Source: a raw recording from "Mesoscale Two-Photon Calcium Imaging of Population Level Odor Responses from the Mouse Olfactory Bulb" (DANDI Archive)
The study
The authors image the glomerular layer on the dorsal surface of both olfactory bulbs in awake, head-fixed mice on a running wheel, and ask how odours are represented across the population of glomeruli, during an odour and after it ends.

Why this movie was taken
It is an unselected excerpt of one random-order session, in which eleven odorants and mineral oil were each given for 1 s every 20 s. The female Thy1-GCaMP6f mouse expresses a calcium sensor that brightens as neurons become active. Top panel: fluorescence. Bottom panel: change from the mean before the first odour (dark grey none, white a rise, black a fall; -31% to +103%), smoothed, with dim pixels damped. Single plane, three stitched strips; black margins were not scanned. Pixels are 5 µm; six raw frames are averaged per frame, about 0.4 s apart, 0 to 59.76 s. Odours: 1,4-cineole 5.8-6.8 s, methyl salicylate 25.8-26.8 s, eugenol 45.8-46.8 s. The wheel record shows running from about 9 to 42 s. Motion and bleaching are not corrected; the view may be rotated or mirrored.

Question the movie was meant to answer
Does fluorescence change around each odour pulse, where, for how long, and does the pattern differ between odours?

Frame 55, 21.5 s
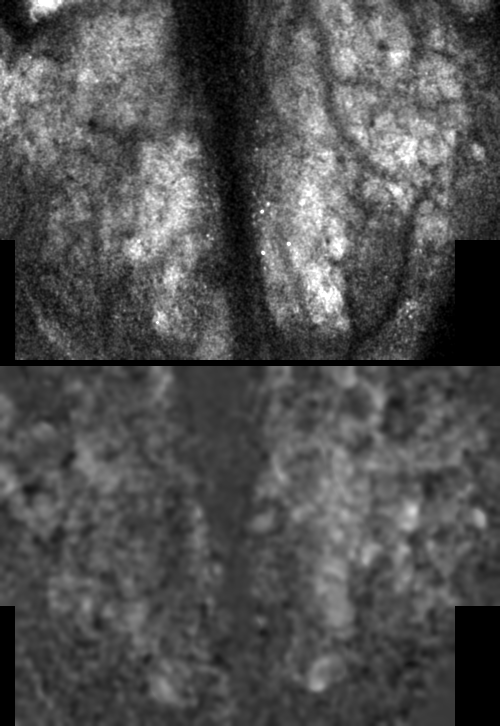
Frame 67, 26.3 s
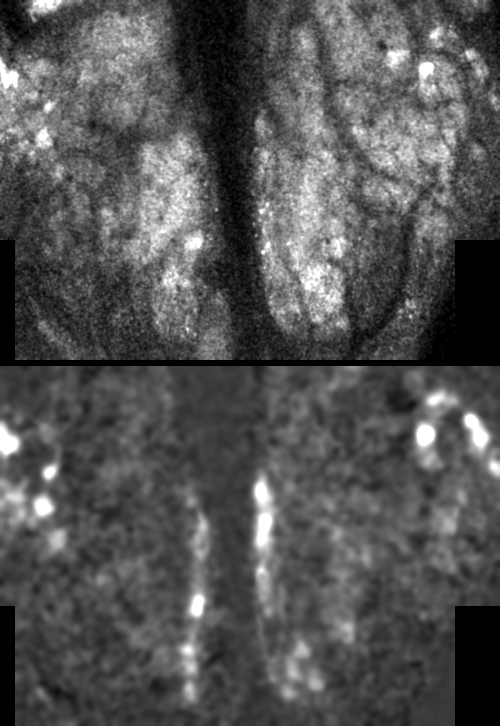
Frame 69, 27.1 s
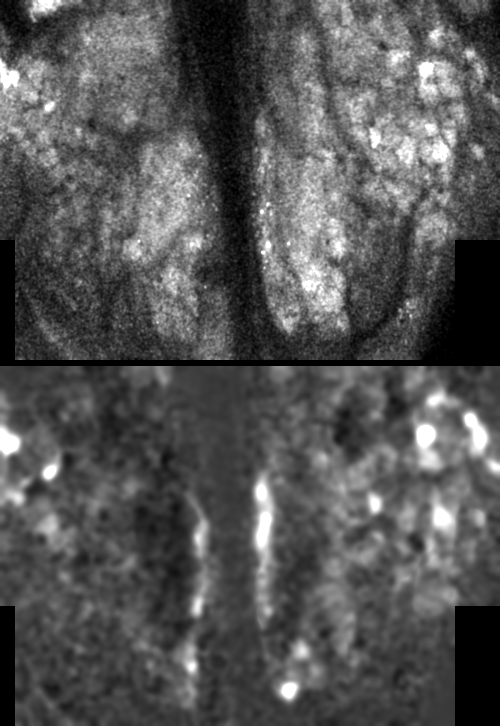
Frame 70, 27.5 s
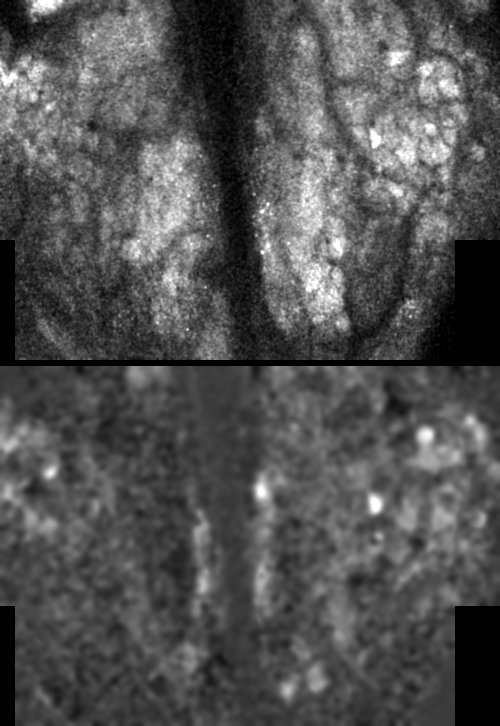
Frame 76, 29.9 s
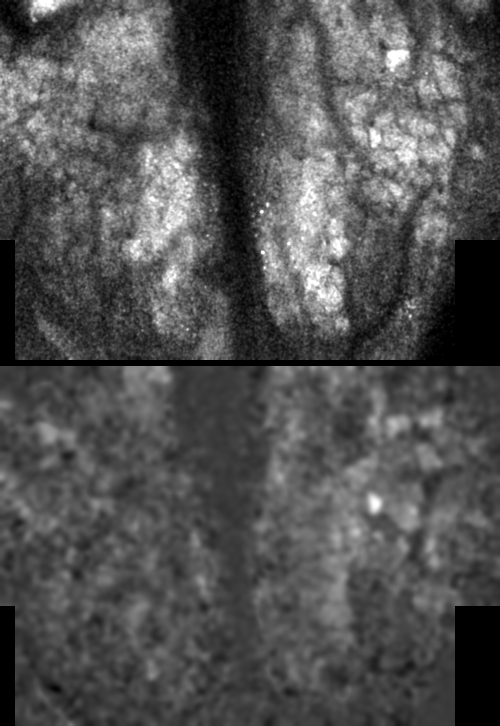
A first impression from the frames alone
A late-recruited glomerulus becomes the sole survivor of the methyl salicylate response. Seen: this site is only moderate when the outer lateral glomeruli and medial edges are already intense. It peaks at 27.1 s, then stays about doubled to roughly 31 s while all other responders are down by 28.7 s. Late start with long persistence is the opposite of a simple high-affinity receptor, which should respond early as well as last. Inference: possible causes are slow odorant uptake or conversion in nasal mucus (a product of the ester could be the real ligand), slow local excitation, or release from inhibition when the early glomeruli fall silent. The eugenol survivor, by contrast, was among the first to respond.

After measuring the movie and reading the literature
A smell input that starts late and lingers
In two of three mice given wintergreen odour, while most responding spots in the smell centre flashed and faded within about two seconds, one small spot started roughly half a second later and glowed for several seconds; why is not known.

Tests that could not be run come first: onset rank over repeated trials, receptor identity, sniff timing, sensory input beside output, and enzyme block. There is one methyl salicylate presentation per mouse, so this is a description of three events, and the cause is untested.

In mouse 125, a one-second pulse lights the outer glomeruli and medial edges within one 0.4-s frame, and most are gone about a second after the pulse. One compact site is at baseline in that first frame, reaches half height 0.4-0.7 s later than most, holds about +0.58 dF/F, and decays over 5 s. It is the strongest survivor but not the only one: 4 of 30 detected sites are both late and lingering. It did not double, and it had already been raised after cineole and during running, so selectivity is not shown there.

It recurs in 2 of 3 mice. In mouse 124, which was still, one site ranks first of 12 in both lateness and persistence. Mouse 141 has a weak candidate. A mirror partner in the other bulb appears in mouse 125 (above 99% of same-bulb discs, but below the whole-field null maximum) and is absent in mice 124 and 141.

The first reader saw late start with long persistence as a paradox. One slow filter produces both. A leaky integrator of the fast time course fits mouse 125 to within noise; it only approximates mice 124 and 141. Release from inhibition fails on timing. Output-circuit persistence, slow clearance or binding, and conversion in mucus remain open.

Could processing have made it? Averaging six frames blurs onset to 0.4 s and hides sniffs, but acts equally on every site, and fast sites in the same recording are not delayed. Several compared sites lie in the same rows as the late site, so strip stitching is an unlikely cause. Motion was uncorrected but measured steady. A single plane cannot exclude a contribution from another depth. The excerpt hides the other trials, which is the main limit: a chance event is improbable but not excluded. The tail was measured in the fluorescence panel, so smoothing and scaling of the change panel are not its source.

Slow and prolonged glomerular drive is a known kind (PMC8059884; mechanism hints in PMC8578712). The source paper treats persistence as population ON and OFF states; the passages read do not describe this site. What is left as new is this particular late, lingering methyl salicylate site in two mice. The remaining trials in the archive would decide whether it is reliable.

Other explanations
(1) Release from inhibition when early glomeruli fall silent: contradicted by timing. The site is at plateau in frame 69 while early sites are at 0.86 of maximum; they fall at frame 70. 3%.
(2) Separate delay plus separate persistence (two steps): not needed in mouse 125, not excluded in mice 124 and 141, where the single filter misses. 10%.
(3) Running or arousal: mouse 125 ran from 9 to 42 s, and the site was raised during that time, so running may shape its level. It cannot explain mouse 124, which was still. 4% as sole cause.
(4) Spontaneous event coinciding with the odour: one trial each, so not formally excluded; recurrence in mouse 124 argues against. 4%.
(5) Motion, focus, bleaching or averaging artefact: 2%. See full report.
(6) Lingering vapour read by a very sensitive receptor: would predict an early start, as at the eugenol survivor (half-rise about 0.2 s with a tail). By itself does not give the late start. 2%.

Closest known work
NEAREST: PMC8059884 (opened). Glutamate input onto mitral/tufted dendrites differs by glomerulus and odorant, including 'prolonged increases that returned slowly to baseline after odorant offset' and 'slow, facilitating rises', for different glomeruli given one odorant. Same: the kind of kinetics. Different: no methyl salicylate case in the passages read, and no matching of one site between mice. What is left as new is only this specific case.
PMC8578712 (opened): multisynaptic circuits may shape slow patterning; mGluRs implicated in prolonged mitral/tufted responses. A mechanism, not this site.
PMC6768483 (opened): dorsal-bulb sensory responses differ in rise time by region and odour. Rise time only.
PMC5579037 (opened): CYP1a2 converts acetophenone to methyl salicylate, activating MOR161-2. Shows mucus conversion is possible, in another direction; the mouse 124 site gave no acetophenone response (0.03 +/- 0.07).
PMC9352350 (opened): no relevant methyl salicylate passage found by keyword.
PMC3610170 (opened): no keyword match.
PMC6674558: not openable.
PMC6597857, PMC6397951, PMC3240484: abstracts only.

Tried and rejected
Image drift and local neuropil as the cause: rejected. Release from inhibition: wrong timing. 'Sole survivor' and 'odour-selective in mouse 125': withdrawn or narrowed. Bilateral pairing as a general rule: rejected, 1 of 3 mice. Counting late sites across other odours: not used, because the same detector returns four sites for mineral oil, and running or field-wide fluctuation contaminates several windows. The bright bean-shaped site at y57 x395 stays raised by under 0.1 dF/F with a similar ring: not treated as a responder. In mouse 141, two further lateral sites (y187 x428, y187 x471) rise slowly but fall soon after the pulse, and the first does not fit an integrator (0.252 against 0.047).

